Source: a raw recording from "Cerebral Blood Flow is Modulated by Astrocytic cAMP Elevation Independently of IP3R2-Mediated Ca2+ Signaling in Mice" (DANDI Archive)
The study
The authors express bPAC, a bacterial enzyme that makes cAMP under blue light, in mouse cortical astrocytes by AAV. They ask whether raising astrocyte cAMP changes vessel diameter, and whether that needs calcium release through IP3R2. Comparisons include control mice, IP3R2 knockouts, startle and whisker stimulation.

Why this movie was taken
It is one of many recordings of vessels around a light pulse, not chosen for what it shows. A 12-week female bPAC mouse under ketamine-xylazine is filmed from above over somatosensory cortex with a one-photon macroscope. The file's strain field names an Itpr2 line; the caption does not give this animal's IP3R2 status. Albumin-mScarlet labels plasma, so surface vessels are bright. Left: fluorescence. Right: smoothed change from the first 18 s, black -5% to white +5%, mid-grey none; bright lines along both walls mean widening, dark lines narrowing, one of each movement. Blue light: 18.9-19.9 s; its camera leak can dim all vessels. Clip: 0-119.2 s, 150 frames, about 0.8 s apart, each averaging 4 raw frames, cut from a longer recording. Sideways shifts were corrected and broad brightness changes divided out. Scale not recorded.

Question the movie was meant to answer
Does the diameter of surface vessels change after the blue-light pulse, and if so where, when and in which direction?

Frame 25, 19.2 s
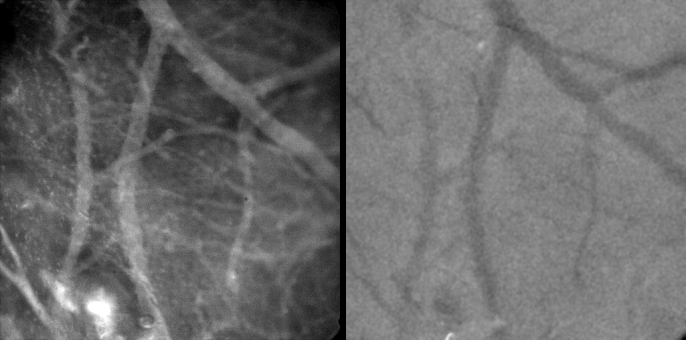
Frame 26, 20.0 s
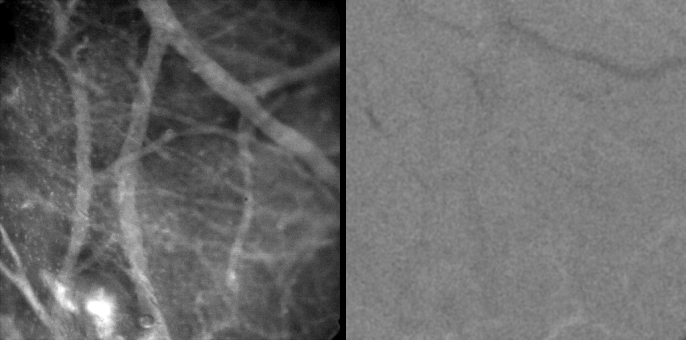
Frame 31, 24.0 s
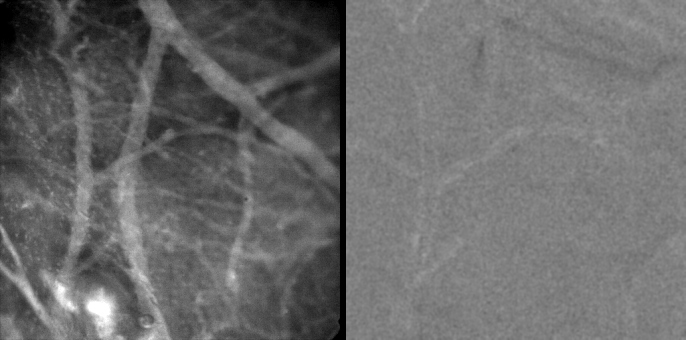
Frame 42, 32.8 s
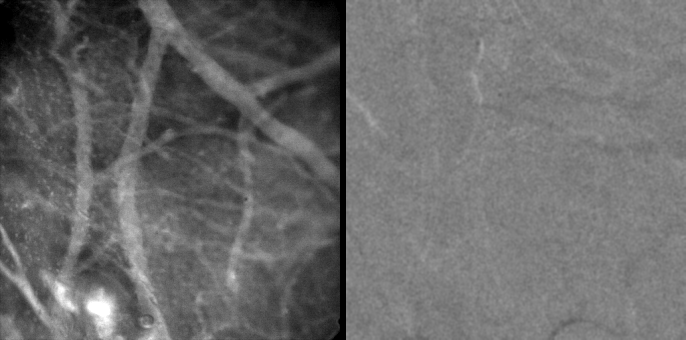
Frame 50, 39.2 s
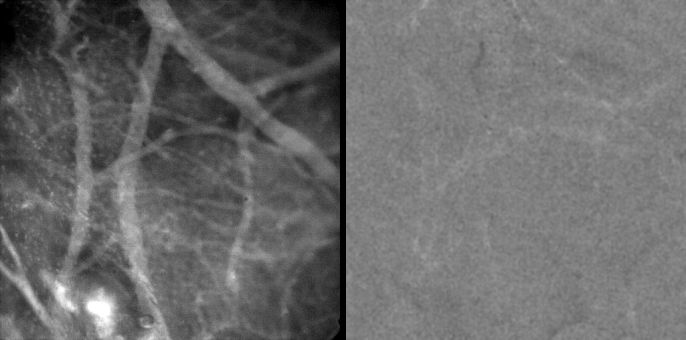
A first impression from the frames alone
Branches appear to widen before the parent trunk and to recover before it. Seen: at 23.2 s the arch and oblique branch are already faintly bright while the trunk walls are barely marked. At 27.2 s both trunk walls are clear. At 30.4 s trace wall lines remain on the trunk while the arch has mostly faded. The earlier notes also have the arch narrowing from 28.0 s and the trunk a little later. Known: dilation can begin at or below the surface and climb upstream to feeding arteries. Inference: the relaxing signal may reach the tree from the tissue side, where astrocyte endfeet lie, and ascend, instead of starting in the trunk. Caveat: a narrow branch shows a larger fractional change for the same signal, so it may only cross the visible threshold earlier. The order of recovery argues only partly against that.

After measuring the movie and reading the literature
Branches leading the trunk is not established
After one blue-light pulse a brain-surface vessel and its branches widened slightly; the branches looked ahead for three frames, but that lead is no larger than chance in this single event, and recovery showed no order.

First, what is missing. The claim needs repeated pulses in this tree, the 5 Hz frames, no-light epochs and a known flow direction. None was available. There is 1 pulse in 1 tree.

The widening is real: trunk walls brighten as a pair, and the arch, oblique branch and left branch brighten with them. It is small, about 3-5% of trunk diameter, and sharpness stayed within about 2%.

The reader's early frames are right. At 23.2 s branches had reached 80% of their own peak and trunk walls 49%, with noise of about 25%. But the lower trunk rises in the same frame, and by 24.8 s the difference is gone. Half-rise times differ by 0.45-0.9 s, about one frame; four of five main intervals exclude zero. A stricter test, shifting one whole waveform onto the other, gave 0.25-0.45 s. Simulated vessels with no lag gave that much in 20-37% of trials. A lag near 2 s would have been seen; 0-0.8 s cannot be told from none.

Earlier recovery of branches is not supported: half-decay differences have no sign, and 71-80% of peak remained in all parts at 29.6-31.2 s.

Against my reading, every cross-correlation has the trunk later. At 37-119 s the branches lead by 0.12-0.15 s with intervals above zero, and movie 186 shows 0.14 s. Movie 170 shows none for its upper right branch. So a small branch lead appears in 2 of 3 trees in ongoing fluctuations. It is a fraction of a frame and may reflect slower wide vessels or fit differences. A pulse-evoked lead appears in 0 of 2 other movies, both noisy.

Could processing produce the order? Averaging 4 raw frames gives 0.8 s steps, as long as the lag at issue, so one frame decides it. Smoothing and percent display favour thin branches over thin wall lines. The pulse's dimming, still visible in the trunk at 20.0 s, can delay trunk brightness. Excerpting leaves one pulse.

The mechanism is untested. Endfeet are not imaged, and blue light dilates arterioles in naive mice and in controls of a related study, though another study saw no light-only flow change.

The nearest paper opened, PMC7481125, shows retrograde dilation at about 1.6 mm/s. A real short lag would be an ordinary case of it; nothing established here is new. The source paper was not found.

About 60%: near-synchronous widening with a threshold effect. About 35%: a true sub-second branch lead.

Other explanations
(1) A true short branch-first lag, below about 0.8 s, as ascending dilation or slower dynamics of the wider vessel would give. FOR: checks as above. AGAINST: not beyond the null in the pulse response, sub-frame elsewhere, absent in 170, one pulse. About 35%.
(2) As part of (1), the signal enters from tissue through endfeet and ascends. No specific evidence: endfeet are not imaged, and blue light alone dilates arterioles in mice without opsin (PMC5290324). The ongoing lead is not confined to the pulse response, which argues against a bPAC-specific cause. About 5%.
(3) Trunk leads. Opposite in sign to all measures here. About 2%.
(4) Motion or focus. Walls brighten in pairs, shift was a separate fit term, and a sharpness index stayed within about 2% of baseline during 20-37 s (pre-pulse SD 0.7%). About 3% as the main cause.

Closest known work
Nearest: PMC7481125 (opened). In awake mice, sensory-evoked hemoglobin response travels from arteriole back to upstream pial artery at about 1.6 mm/s. Same: the proposed direction. Differs: real lag at far higher time resolution, sensory stimulus. Nothing established here is new beyond it; astrocyte cAMP as the trigger would be new but is untested.
PMC4468581 (opened): blue light on ChR2 astrocytes, flow rise spreads at 0.8-1.1 mm/s; it cites 2.4 mm/s along pial artery. It saw no light-only flow change in 4 normal mice, which counts against light alone under its conditions.
PMC6286957 (opened): rat pial dilation, gap junctions; introduction describes distal-to-proximal spread.
PMC10487464 (opened): same kind of albumin-mScarlet thinned-skull imaging, Opto-alpha1AR; modest dilation after blue light also in controls.
PMC5290324 (opened): blue light dilates arterioles in naive mice.
PMC7935492 (abstract only): capillary TRPA1 starts retrograde dilation.

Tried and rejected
TESTS THAT COULD NOT BE RUN: unaveraged 5 Hz frames, repeated pulses in this tree, long no-light epochs, flow direction.
Band brightness was replaced for the trunk by a wall fit because the pulse dims the lumen. Half-rise bootstraps rest on a fitted shape and few frames, so a simulated zero-lag null with injected lags was added. The two disagree on whether zero is excluded; both are reported.
My first version called the ongoing fluctuations in step and the other movies without a consistent lead; a check corrected this.
186: response wall lags against the lower trunk +0.52 to -0.45 s, mixed sign; later sideR leads the lower trunk by 0.32 s [0.03, 0.69]. 170: response wall lags -0.20 to +0.04 s in large vessels, thin loops not correlated with the trunk; later left vessel +0.07 s [0.03, 0.15], a vessel whose rank in the tree is unclear.
Control 179: staggered early levels also occur (22.4-24.8 s over 30-40 s: 0.33/0.51, 0.17/0.33, 0.09/0.34, 0.11/0.22), within noise of 0.09-0.20; its lag intervals span several seconds, so it does not discriminate.
192 (same subject id) and 144 were viewed as maps only.

